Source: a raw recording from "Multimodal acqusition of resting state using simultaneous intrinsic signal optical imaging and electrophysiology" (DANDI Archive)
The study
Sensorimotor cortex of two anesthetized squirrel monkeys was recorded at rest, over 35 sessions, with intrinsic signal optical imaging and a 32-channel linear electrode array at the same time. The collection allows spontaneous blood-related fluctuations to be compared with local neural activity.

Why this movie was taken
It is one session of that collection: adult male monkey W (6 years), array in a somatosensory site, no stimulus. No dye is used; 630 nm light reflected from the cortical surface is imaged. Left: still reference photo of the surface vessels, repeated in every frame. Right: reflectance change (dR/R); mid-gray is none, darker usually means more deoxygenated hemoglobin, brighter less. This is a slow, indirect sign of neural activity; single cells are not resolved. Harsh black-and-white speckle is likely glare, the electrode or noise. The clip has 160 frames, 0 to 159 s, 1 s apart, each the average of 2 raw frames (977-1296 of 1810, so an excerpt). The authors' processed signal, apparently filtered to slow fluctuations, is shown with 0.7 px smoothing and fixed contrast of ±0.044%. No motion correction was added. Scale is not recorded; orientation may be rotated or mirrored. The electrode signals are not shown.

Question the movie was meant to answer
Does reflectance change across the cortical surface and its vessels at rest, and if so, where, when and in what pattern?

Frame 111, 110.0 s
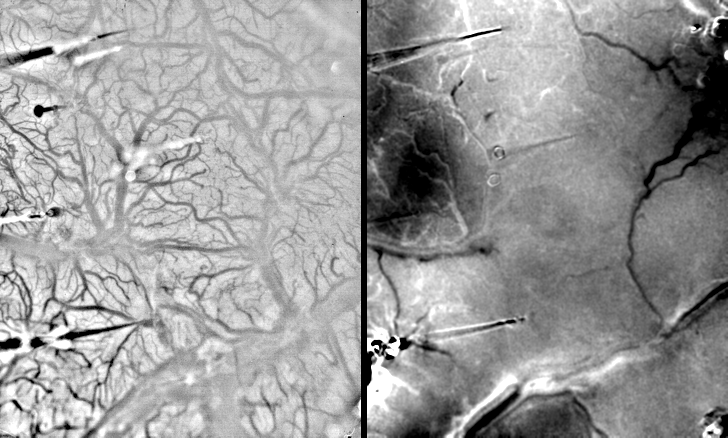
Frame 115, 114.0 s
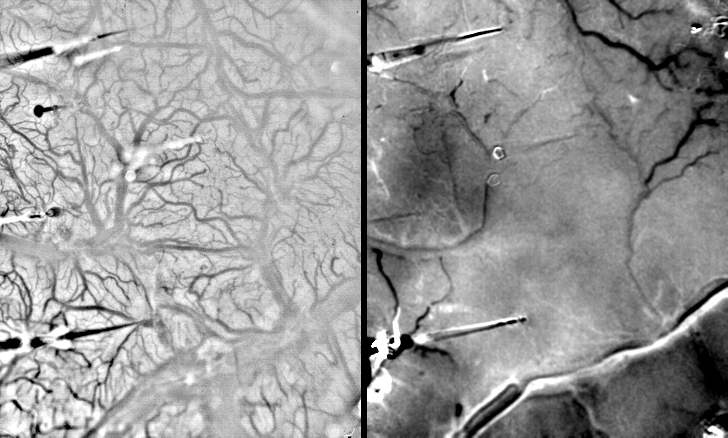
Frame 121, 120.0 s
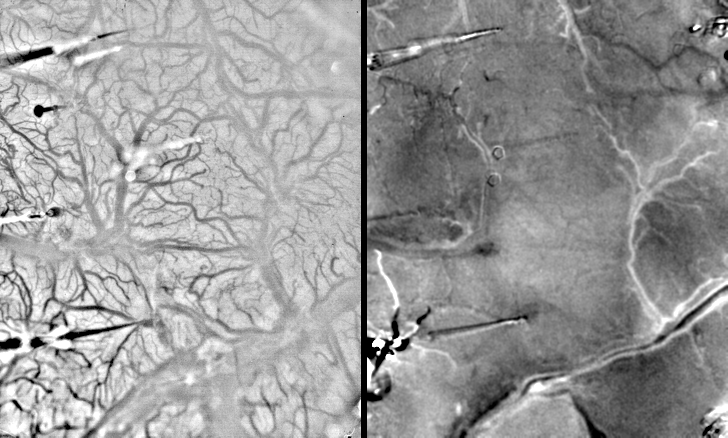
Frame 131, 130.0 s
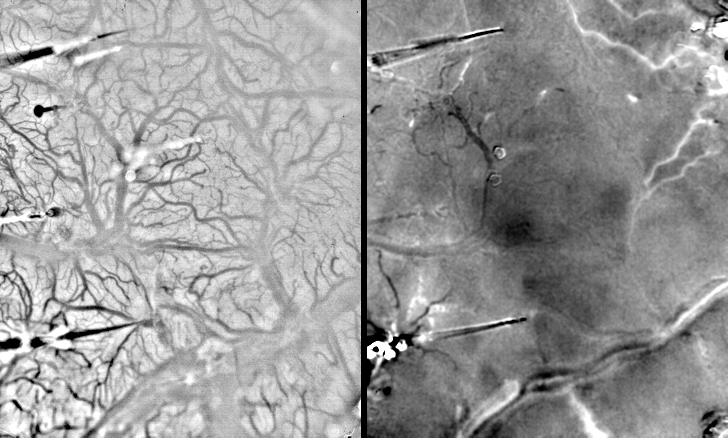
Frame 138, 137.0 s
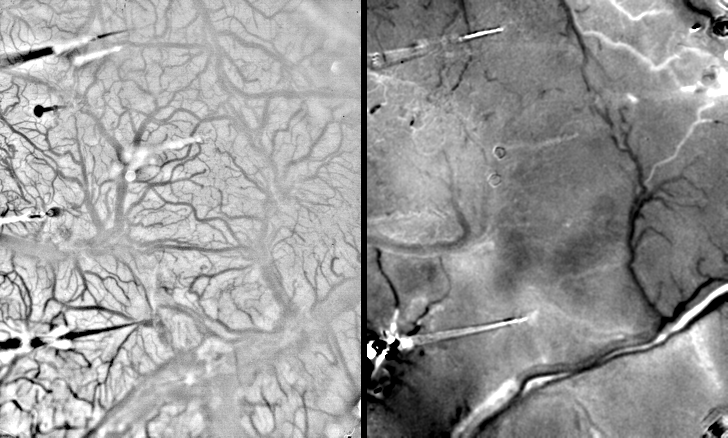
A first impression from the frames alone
A central deficit unfolds in reverse of drainage: root focus, then branches, then tissue. A compact dark focus forms at the trunk's end by about 118-122 s. The fine tree radiating from that point is dark at 127 s. By 130-131 s the tree has faded and a diffuse tissue focus sits at its root. A vein draining a deficit should darken after its tissue. Outward arteriolar dilation, venous pooling backing up from the trunk's end, or a rise in blood volume would fit better. The same tree was bright at 102-105 s, after the tissue deficit of 93-99 s, which is also the wrong sign for simple drainage. If this is a volume event, the later tissue darkening may not be an oxygen deficit at all.

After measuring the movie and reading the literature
Surface vessels darken before tissue, once
In one of the slow dark events in a resting anesthetized monkey's cortex, a vessel junction and fine surface vessels darkened seconds before the tissue between them. The other events in the same places did not show this order, and one color of light cannot tell blood volume from oxygen loss.

The claim that dark signal unfolds in reverse of drainage needs repetition, vessel identity, flow direction and a volume measurement. The last three cannot be had from this movie. Repetition could be tested and came out against it: raw vessels lead their flanking tissue by at least 1.5 s in 4 of 4 branch groups at this event, but in 0 of 17 other dark events in the same places. Bright events are mixed, 3 of 24 leading and 2 of 24 lagging.

The single event is real in the pixels. The junction at the trunk's end crosses half-depth at 120 s and is darkest at 124 s; fine-vessel contrast peaks at 126 s; tissue foci follow at 131-133 s. Raw vessel onsets lead by 1.6-6 s, and motion does not explain it. The vessel masks came from this same event, which favors early vessels.

The picture of a tree filling outward is wrong. Vessel sets attached to the right-hand system darken at the same moment, and the main branch shows no outward delay, though the upper one has a weak trend. The tree does not fade; tissue catches up with it. The tissue signal is a front drifting from the lower left, and the right vein darkens last, near 138 s, as drainage predicts.

The best account is ordinary: a drifting slow fluctuation in which vessels still carry the delayed effect of the preceding bright phase. Trunk and upper branches run opposite to tissue 4-6 s earlier across the movie (r=-0.60 and -0.69), also before this event. Other branches do not reach significance, so this is favored and not shown. An arteriole-first volume change is possible; pial arteries darken on dilating at 620 nm (PMC7741035), but tissue there then brightens, and lanes in the trunk suggest veins.

Processing could contribute. Frame averaging and a common zero-lag filter do not shift identical signals, but unshared background produced a false difference of at least 1.5 s in 7-24% of simulated pairs. The real filter is unknown.

The full sequence was identified in 0 of 5 other movies at coarse viewing. A windowed contrast test exceeds chance in 2 of 3 testable ones, without asymmetry, and no general vessel lead exists in any of six movies.

No paper from the collection was found. The nearest opened work, PMC6099526, describes drifting slow hemoglobin waves on human cortex, some tied to vessels. What remains new is one well-resolved event. The caution that darkness at one wavelength need not mean oxygen loss is fair, and unsettled here.

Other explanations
(a) Arteriolar dilation or inflow first, then tissue and vein: about 25%. For: 4 of 4 vessel groups lead at this event; pial arteries darken on dilating at 620 and 570 nm before veins change (PMC7741035). Against: 0 of 17 other dark events; ordinary dilation then brightens tissue at 620 nm; parallel bright and dark lanes make trunk and vertical vessel look venous; the low branch is dark in the reference. No volume measurement.

(b) Dark venous blood reaching the root from a deep vein or from tissue below-left that darkened at 123-126 s: about 15%. For: dark lower lane of the trunk; root flank bottoms at 125.3 s, 1 s after the root. Against: right-hand vessels change together with it.

(c) Venous backing-up from the root: about 5%. Against: no outward latency on the main branch, separate trees; a weak outward trend in the upper branch is for it.

(d) Processing or display: about 10%. A common zero-lag filter plus 2-frame averaging shifts nothing when backgrounds are shared. With 10-30% unshared background, simulated synchronous events gave a false onset difference of at least 1.5 s in 7-24% and at least 4.5 s in 2-6% of single pairs, either sign. Four agreeing groups make it less likely but they are not independent. Motion fails.

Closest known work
Nearest: PMC6099526 (opened): slow spontaneous hemoglobin oscillations on human cortex, phase drifting over seconds, wavefronts about 0.5-0.8 mm/s, some regions tied to individual vessels. Same: spontaneous slow fronts across tissue and vessels. Differs: human, multi-wavelength, near-sinusoidal. Left as new here: one event in squirrel monkey with vessel-before-tissue timing resolved, no mechanism.

PMC7741035 (opened): evoked imaging, rat, 620 and 570 nm. Same: surface arteries darken early, veins and tissue change later. Differs: evoked; veins and tissue then brighten; volume measured.

PMC11931294 (opened): locomotion in mice lowers total hemoglobin in large draining veins before the arterial rise. Same: large surface veins need not follow tissue. Differs: awake, evoked, opposite sign of volume.

PMC9048976 (opened): no comparable resting sequence in the passages read.

PMC7481125 (not opened; abstract): stimulus-induced dilation propagates upstream to pial arteries; mouse.

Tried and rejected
- Vessel-first order as a repeatable property: rejected. 0 of 17 other dark events; bright events 3 of 24 lead, 2 of 24 lag.
- General vessel lead over all vessel pixels: not found in 6 of 6 movies.
- Contrast-based event table: mixed across events. Its 1-3 s leads at 61 s disappear in raw onsets (differences of 0.3 s in the two groups measured).
- Outward propagation: absent in main branch, weak in upper.
- Rigid motion: rejected as main cause.
- Subtraction bias: does not explain this event, raw onsets lead too; mask selection from the event remains a bias.
- Averaging and filtering: cannot be excluded for a single pair, 7-24% in simulation. The true filter is undocumented; the simulated bands are assumed. The event lies well inside the 160 s excerpt, so cutting the clip does not make it, but the excerpt limits the count of events.
- Arteries from the reference panel: inconclusive.
- Not available: unfiltered data, electrode signals, second wavelength, rest of the 1810 frames.

